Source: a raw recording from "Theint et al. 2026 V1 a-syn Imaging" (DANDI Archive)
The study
The authors inject primary visual cortex (V1) of Thy1-jRGECO1a mice with alpha-synuclein pre-formed fibrils, which seed aggregates in neurons, or with a control solution. They image the awake mice through a cranial window over the following months to ask how this pathology affects spontaneous and visually evoked activity.

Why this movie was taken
It is one of many recordings, here of spontaneous activity in front of a black screen, 2 months after injection. The file does not say which injection this mouse got. Two-photon imaging of upper-layer V1, head-fixed and awake. jRGECO1a, shown in grey, brightens in neurons and their processes when they fire; aggregates are not reported. Left: fluorescence, fixed contrast. Right: dF/F of the same field against each pixel's 30th percentile in the clip, black 0% to white +98%, smoothed; faint flickering grain is photon noise. The clip is a 59.6 s excerpt (raw frames 1574-2173 of 3000, 10 Hz), 4 raw frames averaged, so 0.4 s per frame; 1.1 µm per pixel. Frames are rigidly aligned, but motion in depth remains and bleaching is uncorrected. The clip was not chosen for its content and may be uneventful.

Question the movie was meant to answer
Which cells or processes are active without a visual stimulus, how often, how strongly, and are they active together?

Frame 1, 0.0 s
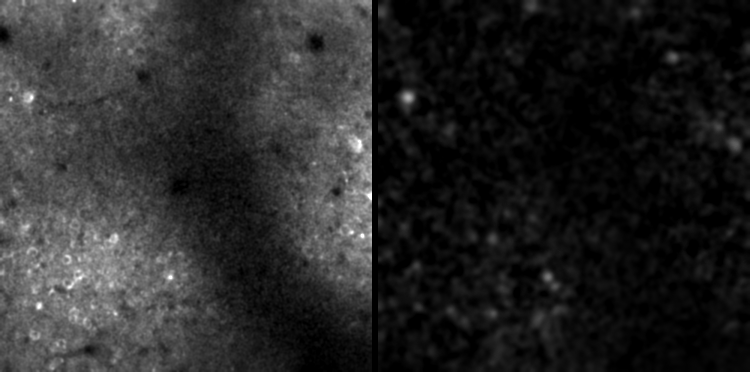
Excitatory neurons in upper-layer V1, mostly pyramidal cells given the Thy1 promoter, are sitting in a largely quiet network with only a few of them carrying raised calcium. Spikes open voltage-gated calcium channels, and jRGECO1a brightens as it binds the calcium that enters. In mouse V1 its signal halves in about 0.1–0.2 s in Thy1 lines [PMC6181368] and about 0.4 s after viral expression [PMC4846379], so each 0.4 s frame shows recent firing rather than single spikes. Many somata in the densest patch appear as rings because the indicator carries a nuclear export signal, while the haze between them is neuropil, the mixed dendrites and axons. The broad dark band is probably the shadow of a surface vessel, and the round dark spots are probably vessels diving into cortex; silence beneath the band is therefore uninformative.

With the screen black, firing must come from recurrent, thalamic and state-related input. The study asks whether seeded alpha-synuclein alters this, but this mouse's injection is unknown.

In dF/F, one soma at the field margin stands out, on the dense patch's side of the vessel shadow but far from the patch, with weaker signals in a small pair bordering the dense patch and in a few cells across the shadow. Most other bright somata show little dF/F, so their brightness reflects resting fluorescence or indicator level. Whether the active cells fire together cannot be judged from one frame.

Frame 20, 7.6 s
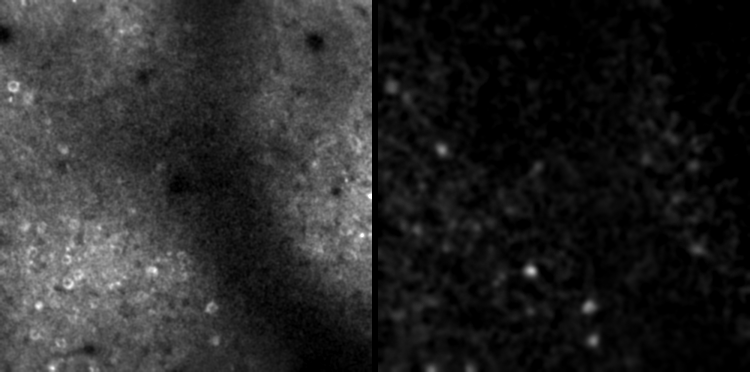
Spontaneous firing passes among small, changing groups of neurons, while one cell stays active far longer than any other. A soma cut by the far-side field edge switches on at 1.6 s, more than doubles its fluorescence, holds that level to 4.0 s and fades over the next 2 s. jRGECO1a decays within a fraction of a second, so this plateau means sustained firing or a prolonged calcium load; one cropped soma cannot tell which.

The soma that led at the start has lost its signal by 0.8 s, and little but the plateau cell and a far-side ring is raised by 1.6 s. Around 4 s several somata on the near side of the vessel shadow carry raised calcium together with a faint neuropil rise. By 5.2 s the membership has partly changed, and by 6.8 s almost all are silent. Now another set is active: one soma in the dense patch, two ring-shaped cells at the shadow's edge and two at the field's margin.

Some cells repeat: one above the dense patch is raised near 4 s and again now, and one across the shadow near 0, 2.4 and 6.4 s, suggesting separate short bursts.

The grouping near 4 s probably reflects shared recurrent or arousal-related input; the resting tissue pattern barely changes, so movement in depth explains little of it, but one episode does not establish synchrony.

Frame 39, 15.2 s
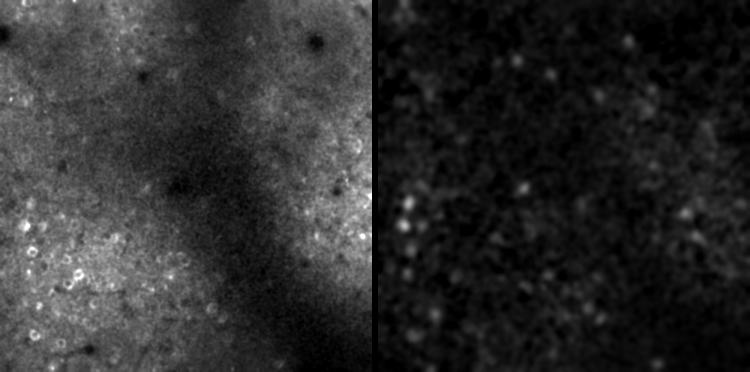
Activity in this V1 patch narrows almost to one neuron, then spreads into a broader set of active cells. As the shadow-edge pair and the dense-patch soma active at 7.6 s fall back, a ring-shaped soma at the near-side field margin, well away from the dense patch, fires in two bouts: it is strong at 8.4–8.8 s, almost silent at 9.2–9.6 s, strong again from 10.0 s with a peak at 11.2 s, and lost by 12.0 s. Its outline stays in view through the gap, so separate spike bursts fit better than one long rise. A close neighbour, the 0.0 s leader, is raised at 9.2 and 10.8 s, just as this cell dips.

At 12.4 s other somata join on both sides of the vessel shadow, including the cell above the patch active at 7.6 s, a shadow-edge soma and a far-side soma bordering the shadow. At 14.4 s a soma at the dense patch's shadow-facing border responds most strongly, amid several raised dense-patch cells and brighter neuropil, and by 15.2 s a row along that patch's outer margin leads.

This turnover suggests loosely shared drive, perhaps arousal or recurrent input, rather than a synchronous burst. The resting tissue pattern alters slightly at 14.0–15.2 s, so movement in depth may have helped reveal some of the later cells.

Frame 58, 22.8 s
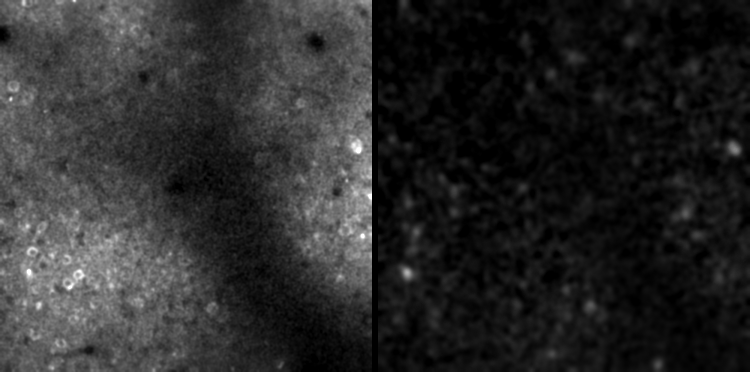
The V1 network alternates between near-silence and scattered co-activity, and some of the same neurons take part repeatedly. At 16.4 s the neuropil signal drops sharply, leaving only a few raised somata. Two of them, the near-side margin soma that led at 0.0 s and a cell across the vessel shadow, fall silent by 17.2 s but return at 18.8–19.2 s within a broader set on both sides of the shadow, led at 19.2 s by a soma on the far side. A far-margin soma then flares alone at 19.6 s, reaching the top of the display range while the others fade, and the episode has collapsed by 20.4 s.

That repetition could reflect a loosely coupled ensemble sharing recurrent or arousal-related input. The resting tissue pattern stays stable throughout, so the return of cells to focus is the weaker explanation.

At 21.6 s a far-side soma brightens strongly with a short process, probably a proximal dendrite, and is lost by 23.2 s. At 22.0 s a dense-patch soma flares while a near-side soma far from it is also raised; both had been moderately raised near 13 s. Now the far-margin soma and a dense-patch soma on the outer margin, weakly raised near 14 s, lead instead.

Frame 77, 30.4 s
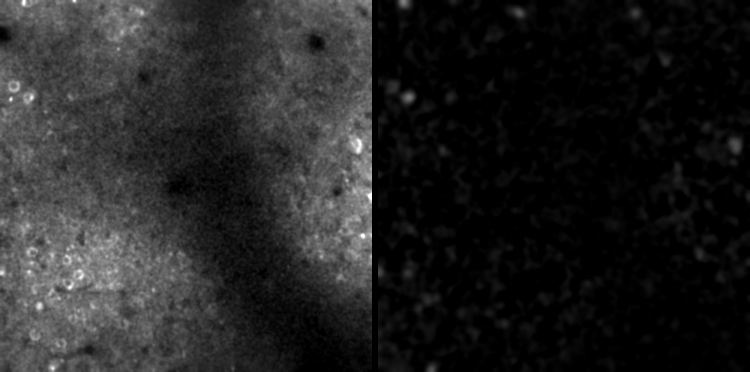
The V1 network moves from scattered, weak firing through several single-cell responses to near-silence. The previous leaders weaken by 24.0 s, and from 24.8 s a soma at the edge of the field beside the dense patch fires in repeated bursts, up to 29.6 s. At 26.4 s neuropil signal rises on both sides of the vessel shadow, with a neighbouring pair on the dense patch's outer margin among the raised somata; one of that pair stays raised and peaks at 27.2 s.

By 28.0 s that background has fallen, but one dense-patch soma and another far from it brighten strongly together, then lose the signal by 28.4 s, probably after brief bursts. The same two were raised together at 22.0 s and near 13 s, so they probably share input more than chance meeting would give, although a direct connection cannot be inferred.

At 28.4 and 29.2 s almost all dF/F vanishes. At 30.0 s an outer-margin soma and the far-margin soma brighten together, and both have largely faded by 30.4 s.

Across the dips, diffuse fluorescence falls by about a tenth while the resting tissue pattern does not change. Reduced shared input and neuropil activity therefore fit better than movement in depth.

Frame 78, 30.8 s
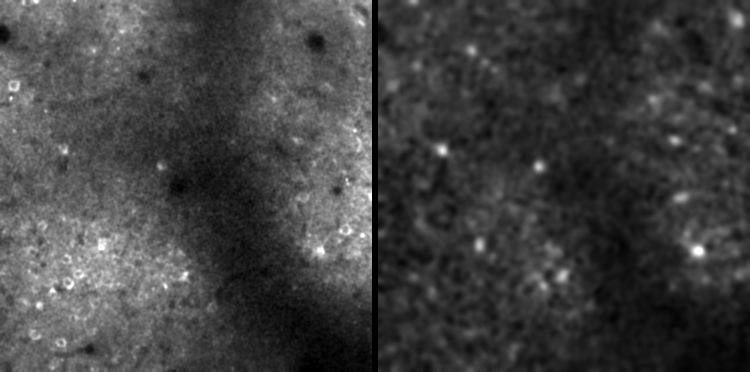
The V1 patch leaves its near-silent state within one 0.4 s frame, with neuropil signal rising on both sides of the vessel shadow and scattered somata brightening together. The strongest is a far-side soma bordering the shadow, with a faint extension that may be a proximal dendrite. Others include two near-side cells well outside the dense patch and several within or along that patch. A shared recurrent or arousal-related input could produce this: spikes would load the somata with calcium while synaptic and axonal activity raised the neuropil.

However, other neurons vanish at the same moment. The far-margin soma and one of a bright pair at the opposite margin lose their ring outlines in the fluorescence itself, faster than falling calcium would readily explain, while many dense-patch rings stay. A tilt or shift in depth, perhaps from the mouse moving, therefore probably swapped some cells in and out of focus. The apparent synchrony likely mixes firing with movement; how the new signals decay should help separate them.

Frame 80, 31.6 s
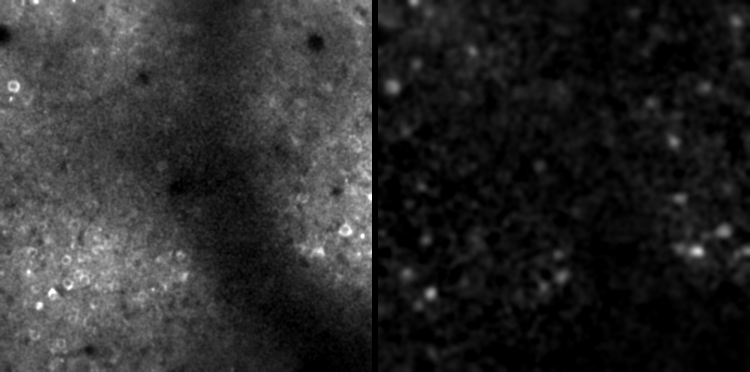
The broader episode breaks up, and the V1 neurons leave it at different rates instead of switching off together. Neuropil signal falls first on the near side of the vessel shadow, lingers across it at 31.2 s and is nearly gone by 31.6 s. Of the two near-side cells outside the dense patch, one halves with each frame and is nearly lost by 31.6 s, which fits calcium clearing after a brief burst, while the other is still faintly raised.

The far-side leader stays raised, so it probably kept firing. At 31.2 s a soma cut by the near-side field edge peaks about as brightly as that leader, then halves by 31.6 s. Another far-side soma peaks with it and dims, while a dense-patch soma brightens at 31.2 s and holds, joined weakly by its neighbours at 31.6 s. Such staggered timing suggests loosely shared drive with individual spiking.

Depth movement still probably contributes, because additional ring-shaped cells become distinct in the dense patch as the haze falls, without matching dF/F signals in most of them.

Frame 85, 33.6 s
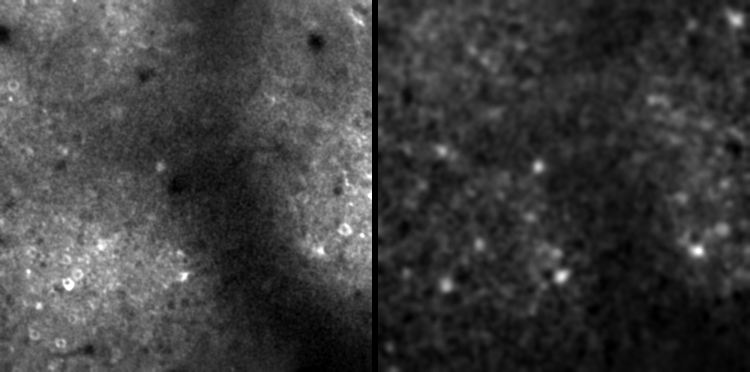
The V1 network falls from scattered activity into near-silence, shows a few isolated single-cell responses, then enters another broad episode within one 0.4 s frame. The far-side leader dims in steps from 31.6 to 32.4 s and is lost by 32.8 s. That is slower than jRGECO1a's own decay, so its spiking probably tapered, though the tissue also returned toward its usual depth.

As the others fade, a near-side soma far from the dense patch stays raised through 32.4 s, when a soma at the shadow's edge also brightens and quickly fades. At 33.2 s one dense-patch ring brightens strongly while its neighbours stay dim, then begins to decline, so this is probably its own spike burst.

At 33.6 s neuropil signal rises on both sides, the far-side leader and shadow-edge soma return, and a soma at the dense patch's shadow-facing border becomes strong. Recurrent or arousal-related input could recruit them together. The leader and shadow-edge soma were also raised together at 8.0, 12.4 and 30.8 s, the first two without a focus change, which favours shared input. However, the resting tissue pattern shifts again at 33.6 s, so depth movement probably contributes to the group onset.

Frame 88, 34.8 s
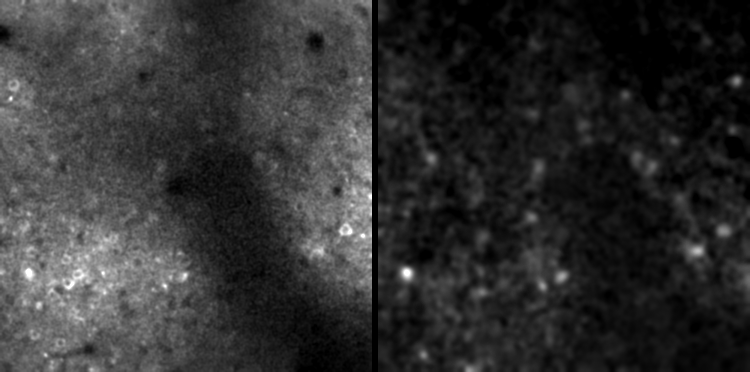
The broad V1 episode gives way to strong responses in individual neurons at staggered times. Across the vessel shadow, a ring-shaped soma only weakly raised at 33.6 s brightens sharply at 34.0 s, stays strong at 34.4 s and drops by 34.8 s. Its ring remains visible throughout, so a brief spike burst followed by calcium clearance fits better than a cell moving into focus. The neighbouring far-side leader and the shadow-edge soma fade over the same period, consistent with their drive ending.

The soma at the dense patch's shadow-facing border dips at 34.0 s, rebounds at 34.4 s and fades again, perhaps from a second burst. At 34.8 s a soma on that patch's outer margin brightens strongly as the others decline.

These offsets argue against tightly synchronous firing. The neuropil signal falls too, especially across the shadow, but the shadow's edge sharpens and bright structures at the far margin disappear, so depth movement probably contributes to that fall.

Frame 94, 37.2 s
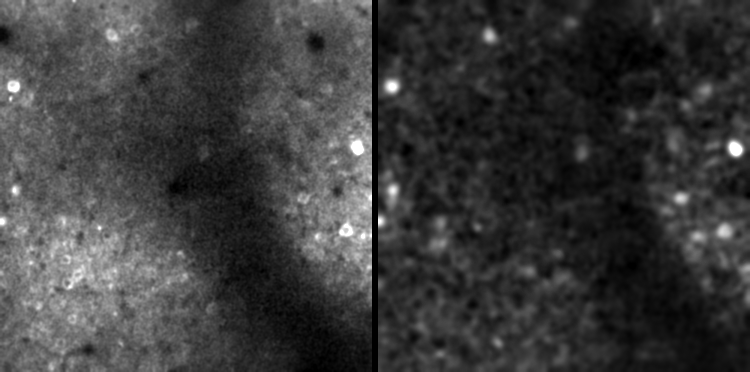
The V1 patch passes from staggered single-cell firing through near-silence into another broad rise. The dense patch's outer-margin leader holds through 35.2 s and fades by 36.4 s, as its firing stops, while a pair above the patch responds briefly at 35.6 s, one of them strongly.

The clearest firing comes from a ring-shaped soma at the near-side field margin, far from the dense patch. It brightens by 35.6 s, dips at 36.0 s, then reaches the top of the display range at 36.4 s and holds there through 37.2 s, although the rest of the field is almost dark at first. Its ring stays in view, so repeated bursts driven by its own inputs fit better than shared drive.

At 37.2 s neuropil signal rises, most strongly across the vessel shadow, where a far-margin soma jumps from near-invisible to the display limit and the far-side ring brightens again. Shared input could recruit both. But the resting tissue pattern is most altered from 34.8 to 38.0 s, when small compact bright structures also dim, so depth movement probably contributes and hides cells that were visible before.

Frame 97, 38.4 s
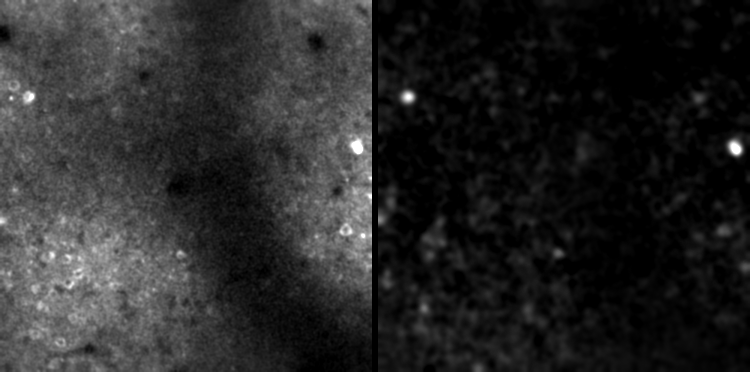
The broad V1 episode collapses to two strongly raised neurons far apart on opposite sides of the vessel shadow, as individual cells drop out at different times. At 37.6 s the near-side margin soma loses nearly half of its signal just as a close neighbour, the 0.0 s leader, jumps to the display limit; the first is almost lost by 38.4 s while the neighbour stays strong. Both cells can be seen side by side, so this is a change in which neuron fires, not a sideways shift. It need not mean one drives the other.

A dense-patch soma brightens only at 37.6 s, probably with a short burst, because its ring remains visible afterwards.

Across the shadow, different somata lead from frame to frame before nearly all fade by 38.4 s. The far-margin soma stays strong while the neuropil empties, so it probably kept spiking and was not merely lifted by background.

Sharper dense-patch rings with little dF/F, and the loss of some margin cells, again suggest that depth movement contributes to the quieting.

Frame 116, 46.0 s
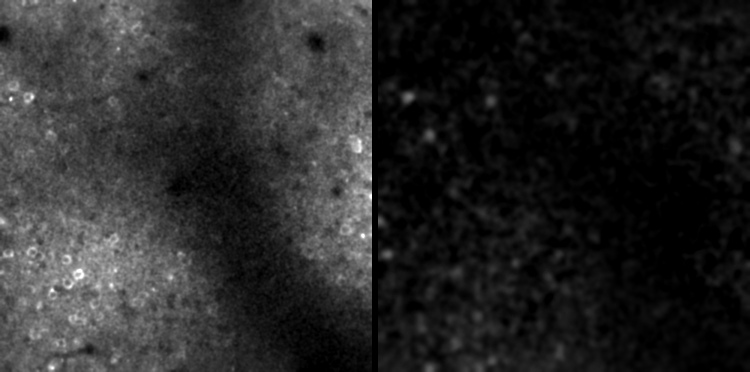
The V1 network passes through a field-wide dip with sparse firing, then one neuron fires almost continuously while others take short turns. At 38.8 s a soma on the dense patch's lower side flares and the near-side margin soma returns, strongest at 39.2 s, as its neighbour fades. The far-margin soma loses most of its signal by 39.6 s while the familiar far-side ring becomes strong. That ring is weak at 40.4–40.8 s, then stays at or near the display limit from 41.2 to 44.0 s, dipping only at 42.4 s. About 3 s at that level needs sustained spiking.

At 43.6 s it shares its strong signal with a soma at the dense patch's shadow-facing border, a lower dense-patch cell and the near-side neighbour. Such brief overlap among distant neurons could reflect shared recurrent or arousal-related input. The ring is fading by 44.4 s, when the far-margin soma and the margin soma flare instead.

At 40.4 s mean fluorescence is about 16% below its usual level, even within the vessel shadow, with another dip at 42.4 s. The resting tissue pattern does not change, so a drop in neuropil activity fits better than movement in depth; diffuse out-of-focus light could carry it into the shadow. By 46.0 s only a few near-side somata are weakly raised.

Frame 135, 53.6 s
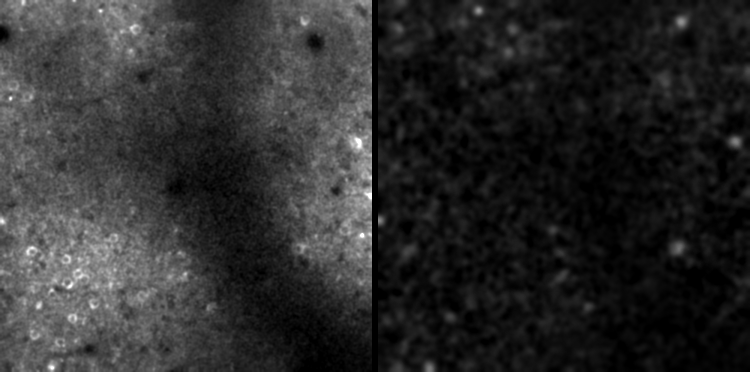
Firing in this V1 patch becomes sparse and passes from neuron to neuron, then nearly disappears before returning in a different scattered set. The far-margin soma leads at 47.2 s, stays raised to 48.0 s and has mostly faded by 48.4 s. One outer dense-patch soma flares at 48.0 s, another dense-patch soma more strongly at 49.2 s, and by 49.6 s one at that patch's shadow-facing side is strongest. At 51.2 s a shadow-edge soma and a close far-side pair take over. Such short turns, with neighbours mostly dim, fit separate spike bursts better than one shared volley.

Two near-side somata raised at 46.0 s are lost at 47.2 s and return by 48.4 s, probably with further bursts.

From 52.0 to 52.8 s nearly all dF/F vanishes, even within the vessel shadow, while dense-patch rings persist. Diffuse fluorescence falls by about a tenth but the resting tissue pattern does not change, so a shared lull in neuropil activity fits better than refocusing. By 53.6 s the far-margin soma is raised again, alongside two distant far-side cells, as the neuropil recovers; shared drive could explain this.

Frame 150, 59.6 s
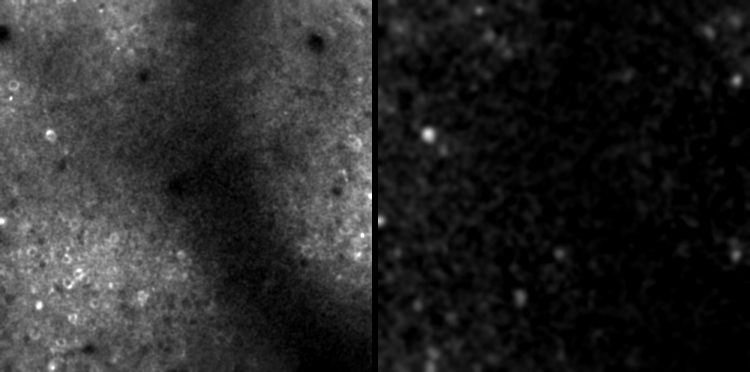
Spontaneous firing in this V1 patch resumes after another field-wide dip and again passes between individual neurons. At 54.4 s almost all dF/F vanishes while the resting tissue pattern stays the same, so a shared lull in neuropil activity is more likely than movement in depth. The far-margin soma stays weakly raised, then strengthens by 55.6 s, suggesting continued spiking.

At 56.8 s neuropil signal rises broadly, without a visible focus change, as two adjacent near-side margin cells brighten, the pair that alternated near 37 s. Both have largely faded by 57.6 s, but at 58.4 s the weaker one flares without its partner, while a soma at the far-side field edge is also strong. Its ring is visible before and after, so a separate spike burst fits best: the pair may share some input without firing in lockstep. By 59.6 s another near-side soma leads; it was nearly invisible before, but with the surrounding tissue unchanged, firing is more likely than refocusing. A dense-patch soma raised at 58.4 s remains weakly active.

Across the clip, a few neurons fire repeatedly within brief, loose groupings, and more cells share frames than independent firing would give. Depth movement clouds mainly 30.8–38.0 s.

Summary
Excitatory neurons in upper-layer V1 fire without patterned visual input, probably driven by recurrent, thalamic and arousal-related activity. Spikes admit calcium, jRGECO1a brightens, and the signal fades within about a frame or two once spiking stops. Individual neurons led in turn: an edge soma that stayed maximal from 1.6 to 4.0 s, a margin soma in two bouts at 8.4–11.2 s, pairs around 28.0 and 38.4 s, a far-side ring almost continuously from 41.2 to 44.0 s, and single cells from 47 to 51 s. Broader episodes with raised neuropil came near 4, 14–15, 18.8, 26.4, 30.8, 33.6, 37.2, 43.6 and 56.8 s, and broke up as cells dropped out at different times. Field-wide dips of about 10–16% came at 6.8, 28.4–29.2, 40.4–40.8, 52.4 and, more weakly, 42.4 and 54.4 s. The resting tissue pattern changed clearly only around 30.8–31.2 and 33.6–38.0 s, and slightly at 14–15 s, so depth movement shaped those rises, whereas the dips look like shared lulls in neuropil activity.

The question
The movie answers this largely. Scattered somata are active, on average about 4% of the detected active cells in any one frame. Most respond only once or a few times, while a few repeat: the far-margin soma was raised in roughly ten episodes in the minute, strongest at 19.6, 37.2–38.4 and 44.4–44.8 s, though some may belong to an adjoining soma. The strongest responses reach or exceed the +98% display limit, while neuropil changes are weaker; processes were rarely resolved (21.6 s, perhaps 30.8 s). Cells are active together more than independently firing cells would be, even with the 30.8–38 s movement left out, but in loose groups (33.6 s) rather than in lockstep (34.0–34.8 s). A dense-patch soma and a distant near-side soma rose together near 13, 22, 28 and 44 s. One mouse with unknown injection cannot show an effect of alpha-synuclein.

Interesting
First, two adjacent near-side neurons traded activity at 8.4–11.2, 36.8–39.2 and 43.6–45.6 s, yet brightened together at 56.8 s. Over the whole clip their signals are essentially uncorrelated, so local inhibition is only one possibility and separate inputs are the simpler one. Confidence is low; longer, faster recordings, then paired recording, would test it.

Second, the three largest neuropil rises (30.8, 33.6, 37.2 s) coincide with focus changes, and a recording from another mouse shows the same coincidence, while the rises at 4, 43.6 and 56.8 s do not. Movement or arousal of the mouse could both shift the tissue and excite V1. I am fairly confident that the largest rises coincide with movement, but not about cause. Running and pupil tracking, with a calcium-insensitive reference fluorophore or fast volumetric imaging, would separate them.

Third, small compact spots, including one beside that pair, stay bright without matching dF/F, and such structures hold their brightness through the field-wide dips, which argues against a loss of illumination there. They could be indicator held in lysosomes, as reported for jRGECO1a in mouse V1 [PMC4846379] and in Thy1 lines [PMC6181368], or lipofuscin; they should not be read as aggregates. Confidence is moderate to low; spectral imaging and LAMP1 and phospho-synuclein staining would distinguish these.

